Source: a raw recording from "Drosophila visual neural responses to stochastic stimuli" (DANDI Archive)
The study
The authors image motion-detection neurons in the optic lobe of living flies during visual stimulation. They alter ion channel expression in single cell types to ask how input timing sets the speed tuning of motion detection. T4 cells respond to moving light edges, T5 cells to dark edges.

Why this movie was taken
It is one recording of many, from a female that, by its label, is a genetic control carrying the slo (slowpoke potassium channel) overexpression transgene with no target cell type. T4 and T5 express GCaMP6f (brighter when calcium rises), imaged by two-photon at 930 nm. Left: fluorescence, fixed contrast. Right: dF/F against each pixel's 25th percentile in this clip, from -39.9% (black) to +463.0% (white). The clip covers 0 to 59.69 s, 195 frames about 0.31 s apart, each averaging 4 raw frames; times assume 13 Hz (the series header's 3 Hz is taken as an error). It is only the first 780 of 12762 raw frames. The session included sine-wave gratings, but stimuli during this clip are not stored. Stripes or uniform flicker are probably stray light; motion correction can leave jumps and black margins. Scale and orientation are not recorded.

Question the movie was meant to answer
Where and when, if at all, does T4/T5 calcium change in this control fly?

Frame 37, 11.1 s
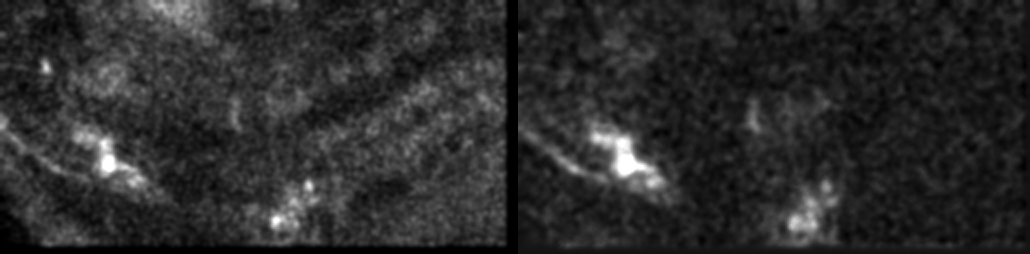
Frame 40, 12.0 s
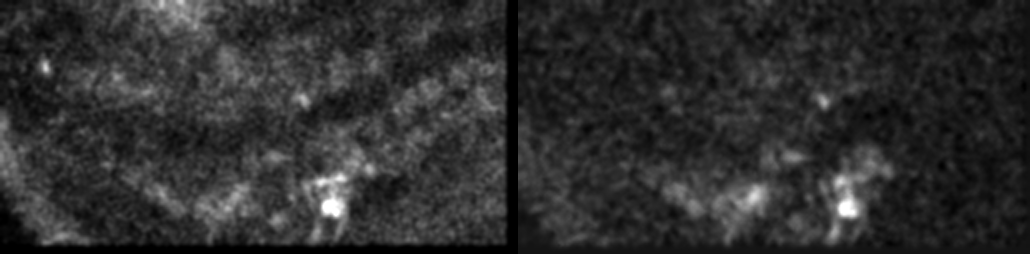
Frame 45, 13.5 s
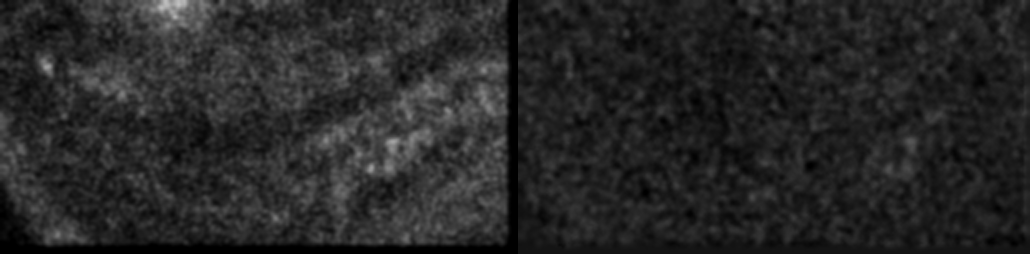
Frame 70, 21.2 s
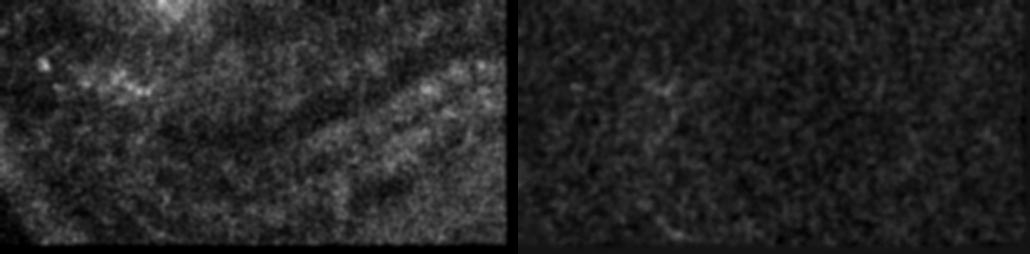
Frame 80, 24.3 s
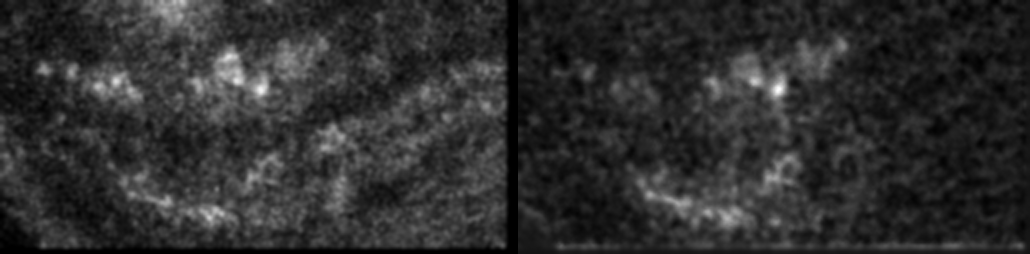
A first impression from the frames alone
Bouts follow a two-by-two design: sweep order changes every two bouts, recruited cell set changes every bout. Seen: sweep order runs forward, forward, backward, backward, while the rim and lower-margin cluster are prominent only in bouts 1, 3 and 5 and the curved neurite only in 2 and 4. The order in the unfinished fifth bout is only partly known. Established: T4 responds to light edges and T5 to dark edges, and both are direction-selective. Inference: the bout-by-bout alternation may be edge polarity, so one set would be mainly T4 and the other mainly T5. That would split two cell types sharing one indicator without stimulus records. Alternating axis or position of the stimulus could give the same pattern.

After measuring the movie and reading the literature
Alternating bouts match alternating light and dark edges
Stray screen light leaking into the recording suggests that the fly saw a light edge, then a dark edge, in one sweep direction and then in the other, which would explain why partly different motion-detecting cells lit up in alternate bouts.

T4 and T5 are the fly's first direction-selective neurons: T4 signals moving light edges, T5 moving dark edges. The first reader saw sweeps run forward, forward, backward, backward while the active cells changed each bout, and guessed alternating edge polarity. No stimulus log, T4-only recording or later frames were available, so this cannot be settled directly.

Most of the observation stands. Bouts recur about every 12.3 s, and five of five other flies show the same sweep order at the same times, so the pattern belongs to the stimulus. The lower-left rim is strict in five of five bouts: dF/F 0.72, 1.25, 1.50 in bouts 1, 3, 5, and 0.07, 0.04 in bouts 2, 4. The curved neurite is visible in bouts 2 and 4. The clean split is not there: the lower cluster responds in every bout, a left arc follows sweep direction, and 919 of 1969 responsive blocks respond in both odd and even bouts. Bouts of like odd/even status resemble each other more than bouts sharing nothing by 0.24 (0.17 to 0.32), and bouts sharing sweep by 0.12 (0.05 to 0.20). In two other flies sweep matters more.

The strongest evidence is not neural. In the dimmest pixels the background steps up, down, up, down across bouts 1-4: +16, -23, +22, -24 raw units. Low-activity pixels agree, and the signs hold in five of six movies; rec_15983070 disagrees. In four of six the step does not scale with baseline fluorescence, as expected of stray screen light rather than calcium; it fails in the two most disturbed movies, and the brightest pixels break the pattern in two movies. The screen therefore probably brightened in bouts 1 and 3 and darkened in 2 and 4. With sweeping responses, light and dark edges in two directions is the best account, about 0.85.

In four of four flies measured, a rim responds only to brightening. I infer it is proximal medulla, where T4 but not T5 has dendrites (anatomy). Calling the upper band T5 is a guess.

None of this is new biology. Opening T4/T5 sessions with ON and OFF edges to sort cells is published routine (PMC13211874). The source paper could not be opened; the record mentions only gratings. What remains is practical: stray light may restore lost stimulus polarity in public recordings.

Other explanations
1. Alternating axis or position with fixed polarity (about 0.05). For: would alternate cell sets. Against: one image axis in all four bouts and background steps reversing each bout in 5 of 6 movies.
2. Alternating tonic or out-of-focus calcium makes the plateaus (about 0.06). Against: additive in 4 of 6 movies, present in the dimmest and least active pixels. For: additivity fails in two movies. The rim result would stand.
3. Full-field flashes or a mix of flash and edge (about 0.04). For: early, nearly simultaneous activity in bouts 1, 3, 5. Against: sweeps lasting seconds in all six movies.
4. Motion, registration, focus or processing artefact (about 0.02). Against: same timing in six flies; rim unchanged without background subtraction.
5. Spontaneous or state-driven bouts (under 0.01). Against: matching clock times in six flies.

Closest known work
Nearest: PMC13211874 (opened). Same: T4/T5 GCaMP6f recordings 'always started by showing ON and OFF edges moving into four directions'; pixels grouped as ON or OFF preferring, with contrast- and direction-selectivity indices. Different: stimulus known, four directions, 20 deg/s, different experiments. Left as new: only that polarity can be read back from stray light when the log is missing.
PMC5582866 (opened). Same: T4 prefers brightness increments, T5 decrements; ON and OFF edges used to measure each; T4 dendrites in proximal medulla, T5 in lobula. Different: stimulus known.
PMC5737883 (opened). Same: T4 and T5 dendrites imaged together and told apart by place. Different: one subtype, reverse-phi.
PMC5047565 (not opened). Abstract: lobula plate layers and motion direction; no polarity split.
PMC7515906 (not opened). Abstract: bandpass filters for imaging with projected stimuli.

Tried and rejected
- My own first conclusion that the curved neurite follows sweep direction: withdrawn. Its pixel trace was contaminated by the neighbouring arc; frames show it in bouts 2 and 4.
- Two disjoint cell sets: rejected; 919 blocks respond to both, above the 749 expected if independent.
- Polarity as the stronger map axis in every fly: rejected. Sweep sharing is larger in rec_15982426 (0.20 against 0.09) and rec_15983070 (0.24 against 0.12). On plain correlations r24 is negative in both (-0.08, -0.10) and r13 is 0.00 in rec_15983037.
- Background step in rec_15983070 on the stiller half of frames: still wrong signs.
- First ROI script failed; redone after 2-pixel panel alignment, r 0.95.
- Bout 5 correlates with bout 3 (0.42) more than bout 1 (0.28), so a restart of a four-bout cycle is untested.
- Projection, averaging or excerpting: one plane, no projection. Four-frame averaging blurs to 0.31 s and cannot make steps of opposite sign lasting over 10 s. Contrast and gamma were inverted to raw units from 8-bit frames, so absolute values are approximate (about 5 units per grey level in the main movie). The excerpt does limit the claim: 780 of 12762 frames.

